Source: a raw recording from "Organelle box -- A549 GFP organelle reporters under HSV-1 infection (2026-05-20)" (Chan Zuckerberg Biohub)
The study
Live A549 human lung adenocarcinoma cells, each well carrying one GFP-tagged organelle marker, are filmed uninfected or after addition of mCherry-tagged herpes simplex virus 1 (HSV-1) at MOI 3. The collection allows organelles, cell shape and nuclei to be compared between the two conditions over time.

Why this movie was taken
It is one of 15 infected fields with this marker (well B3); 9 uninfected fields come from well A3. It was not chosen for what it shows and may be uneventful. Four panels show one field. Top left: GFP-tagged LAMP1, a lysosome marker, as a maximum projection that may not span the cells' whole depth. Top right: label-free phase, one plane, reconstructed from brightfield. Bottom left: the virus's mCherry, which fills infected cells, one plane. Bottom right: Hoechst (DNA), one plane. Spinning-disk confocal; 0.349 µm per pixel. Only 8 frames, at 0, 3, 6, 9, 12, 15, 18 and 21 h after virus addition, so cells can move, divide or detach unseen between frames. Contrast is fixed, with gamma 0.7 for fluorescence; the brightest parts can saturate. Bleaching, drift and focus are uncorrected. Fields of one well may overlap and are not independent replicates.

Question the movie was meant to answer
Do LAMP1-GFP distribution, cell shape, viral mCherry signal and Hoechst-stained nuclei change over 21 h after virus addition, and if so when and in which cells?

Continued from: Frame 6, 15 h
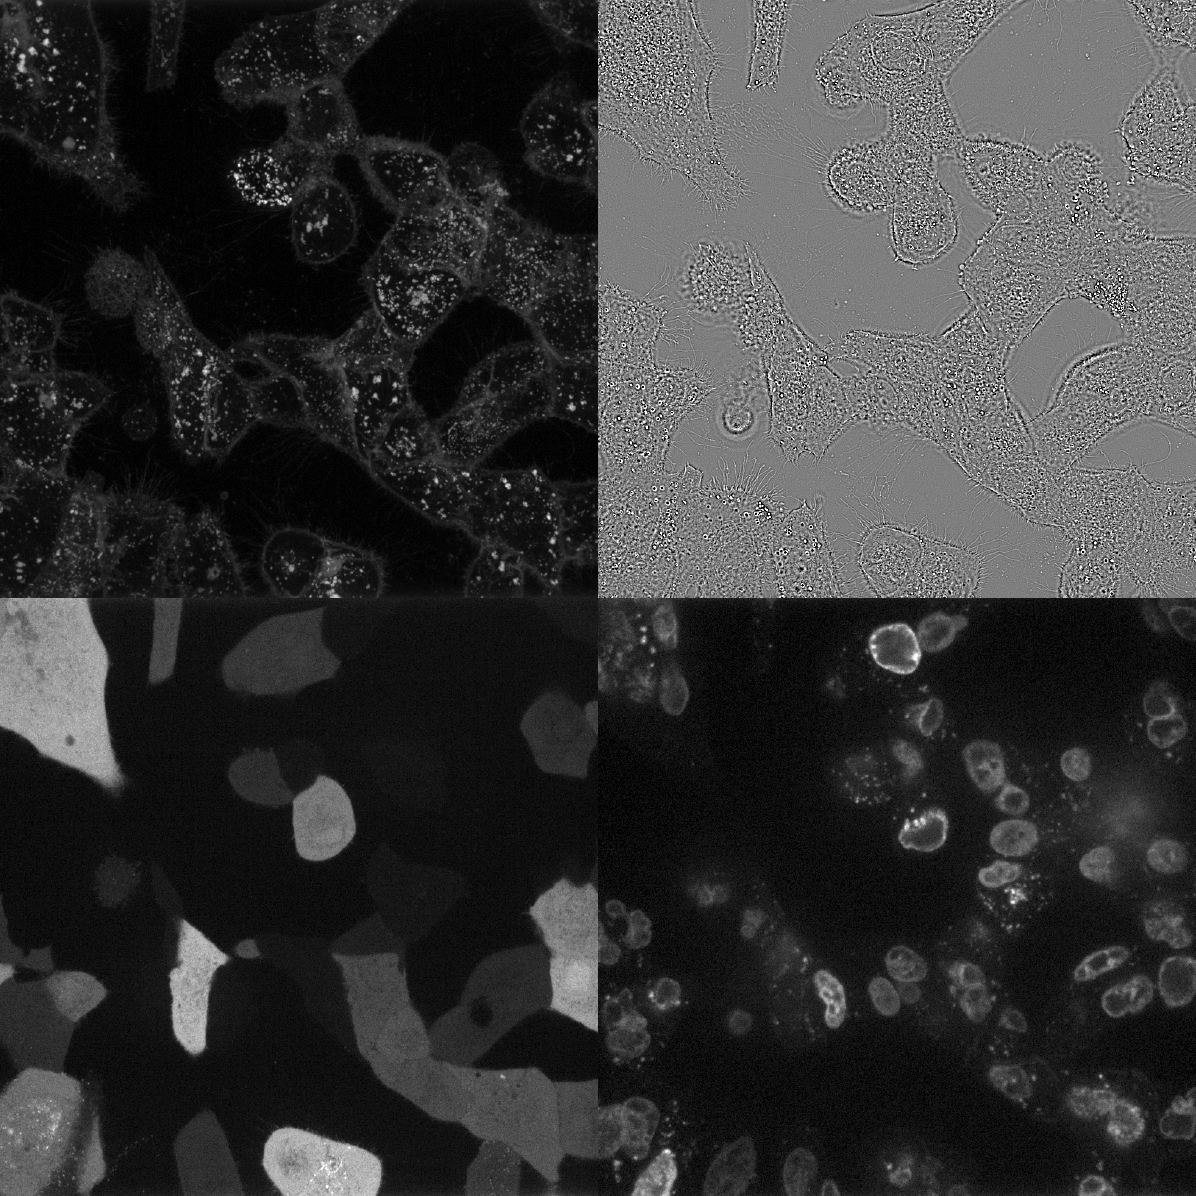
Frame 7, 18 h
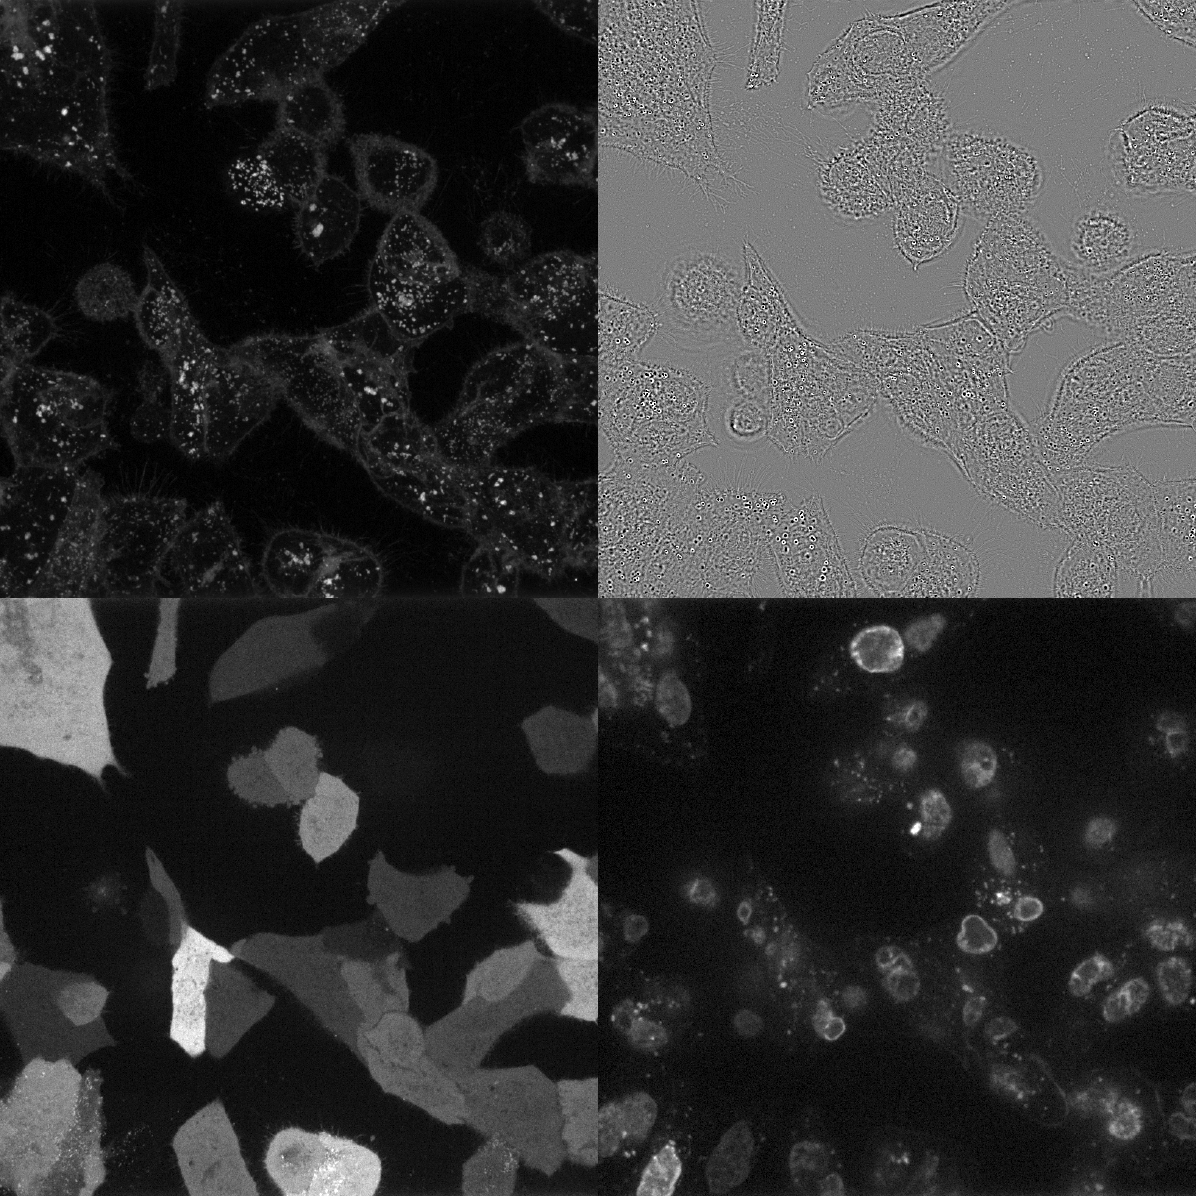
Late-starting cells are now catching up in viral gene expression. One member of the compact trio, the cell beside the bright central expresser and several cells in the cord have gone from barely detectable to clearly mCherry-positive, while the corner cell gains little. In the lower-edge pair a step has returned with its order reversed: the cell that was dimmer at 12 h is now the brighter. A cord pair that was even at 15 h has likewise separated in the reverse order. Their evenness at 15 h was therefore catch-up in passing, not lasting cytoplasmic mixing. The corner pair stays even, so it remains the candidate for fusion.

Chromatin displacement follows the same staggered course: nuclei near the brightening LAMP1-rich cell are now thin Hoechst rims around dark interiors. An intense, compact Hoechst body beside the nucleus of the trio's brightest cell coincides with that cell's largest LAMP1 body, so it is probably a swollen lysosome holding dye or DNA rather than a free nuclear fragment, though bleed-through may contribute.

The sheet keeps losing contacts, and one weakly or non-expressing cell is now isolated and spherical. Another rounded cell fades in mCherry but keeps its LAMP1 outline; lifting from the single mCherry plane or leakage could explain this. Rounding still does not track mCherry closely. LAMP1 bodies stay coarse in many expressers, without a uniform shift in position.

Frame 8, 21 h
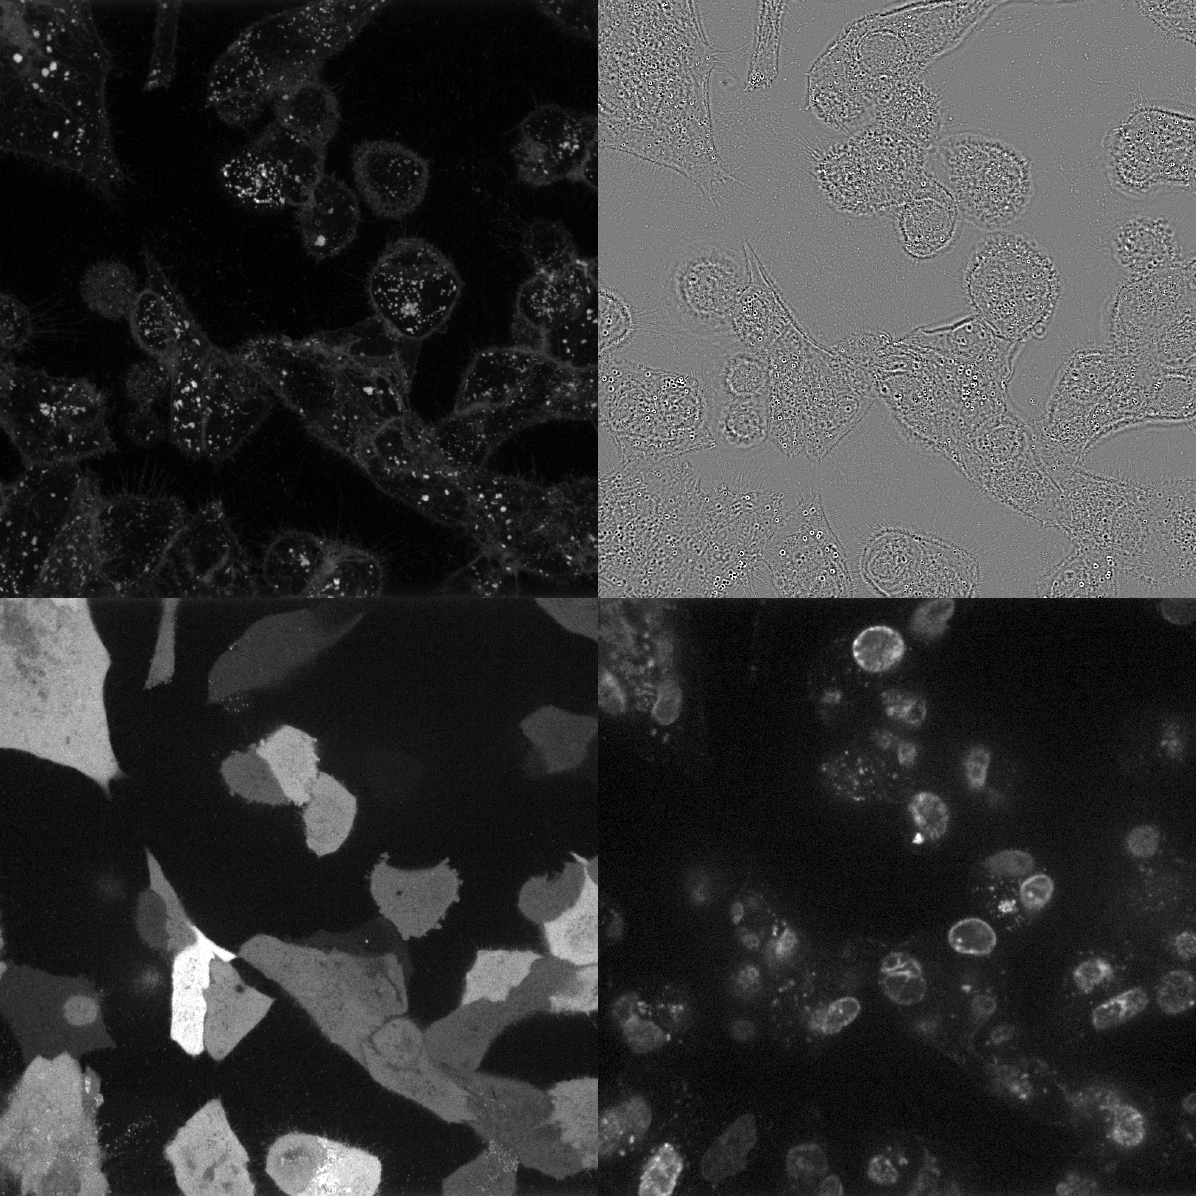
Viral gene expression keeps rising in late starters: the late member of the compact trio has overtaken the early, brightest one, and the cell beside the central expresser brightens clearly.

Two cord cells that differed in mCherry at 18 h are now almost even. Fusion and cytoplasmic mixing would explain this, but the dimmer cell could have caught up, as happened transiently in two other pairs at 15 h. Their neighbours keep sharp steps and a rounded cell within the cord keeps its outline, so any fusion remains local. The lower-edge pair's reversed step has widened, confirming separate cytoplasm, while the corner pair stays even.

The central LAMP1-rich cell has pulled away from the cord and rounded with a fringed margin as its mCherry rises, so its lysosome crowding may partly reflect contraction. Nearby nuclei are smooth Hoechst shells, and one cord nucleus has septa between dark regions, consistent with enlarging replication compartments. The fading rounded cell loses mCherry and Hoechst but keeps LAMP1, favouring lifting from the single plane, though lysis remains possible. Where the rounded expresser vanished at 15 h, a rounded body with faint mCherry and Hoechst now sits beside the mCherry-negative one; it may be the same cell settling back into view or a neighbour moving in. LAMP1 bodies stay coarse without a common repositioning.

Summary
HSV-1 delivers its genome to the nucleus, expresses viral genes and builds replication compartments that are known to push host chromatin outward [PMC5378911]. This A549 sheet begins confluent, with scattered LAMP1 lysosomes, textured nuclei and no viral mCherry. At 6 h two cells carry a faint haze, while a gap opens among mCherry-negative cells. By 9 h a minority clearly express mCherry and more gaps have opened. By 12 h more than a dozen cells express it, and Hoechst rims around dark interiors appear in several, probably marking replication compartments. By 15 h most remaining cells are positive and many nuclei are hollowed. Late starters catch up and some overtake early ones through 21 h, so intensities stay very unequal. Meanwhile the sheet contracts into cords and isolated rounded cells, leaving about 60% of the field covered, although the early-expressing corner cell stays spread. From 12 h, more clearly by 15 h, LAMP1 bodies become coarser and sparser. Before detectable mCherry, one LAMP1-rich cell tightens its lysosome cluster by 3 h, then loosens and regathers it.

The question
This movie largely answers yes for the field, with cause less certain. Viral mCherry clearly rises from 9 h, in a minority first and most remaining cells by 15 h. Hoechst patterns change from 12 h, first convincingly in mCherry-positive cells, then widely at 15–21 h. Shape changes from 6–9 h, beginning with gaps beside mCherry-negative cells; rounding follows later and tracks mCherry poorly. LAMP1 coarsens from 12–15 h in expressers and also in cells with little mCherry, without a shared shift in position: bodies above 2.5 µm² rise from 13% to 33%. Two uninfected fields show no cell-filling mCherry and no widespread nuclear hollowing, keep this LAMP1 share near 17–22%, and fill their gaps instead of opening them. Two other infected fields lose cover and gain mCherry as this one does. The differences therefore fit infection, but the control fields began sparser and come from a single well. LAMP1-GFP and Hoechst also dim without virus, so dimming alone cannot be credited to it. Baseline nuclei were irregular, 3 h gaps make cell identities uncertain, and single-plane mCherry and Hoechst weaken as cells lift.

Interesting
1. Retraction precedes detectable mCherry locally (6–9 h). Early infection below detection or signals from infected neighbours could cause it; imaging alone is less likely, because uninfected fields close their gaps, though they started sparser. Timing is clear; cause is unknown. Compare gap area in density-matched uninfected and UV-inactivated-virus wells, and stain immediate-early ICP4.

2. Some neighbours' mCherry steps vanish. In the lower-edge pair and one cord pair the step returns reversed by 18 h, so late cells simply overtook early ones. The corner pair loses its step and LAMP1 border by 15 h and stays even, the best candidate for fusion; another cord pair, even at 21 h, is untested. Moderate confidence for the corner, low for the cord. Image every few minutes with a membrane marker, mix differently labelled cells, and block glycoprotein B or D.

3. LAMP1 bodies coarsen, and bright mCherry specks appear in some expressers by 12 h. The specks overlap LAMP1 little more than chance, so viral aggregates are likelier than lysosomal uptake. In one cell a large LAMP1 body coincides with intense Hoechst, possibly a swollen lysosome holding dye or DNA. Coarsening is moderately sure, though rounding and projection could crowd lysosomes. Image z-stacks with an acidity probe and capsid staining, measure lysosome size against mCherry in cells matched for shape, and block viral DNA synthesis with acyclovir.

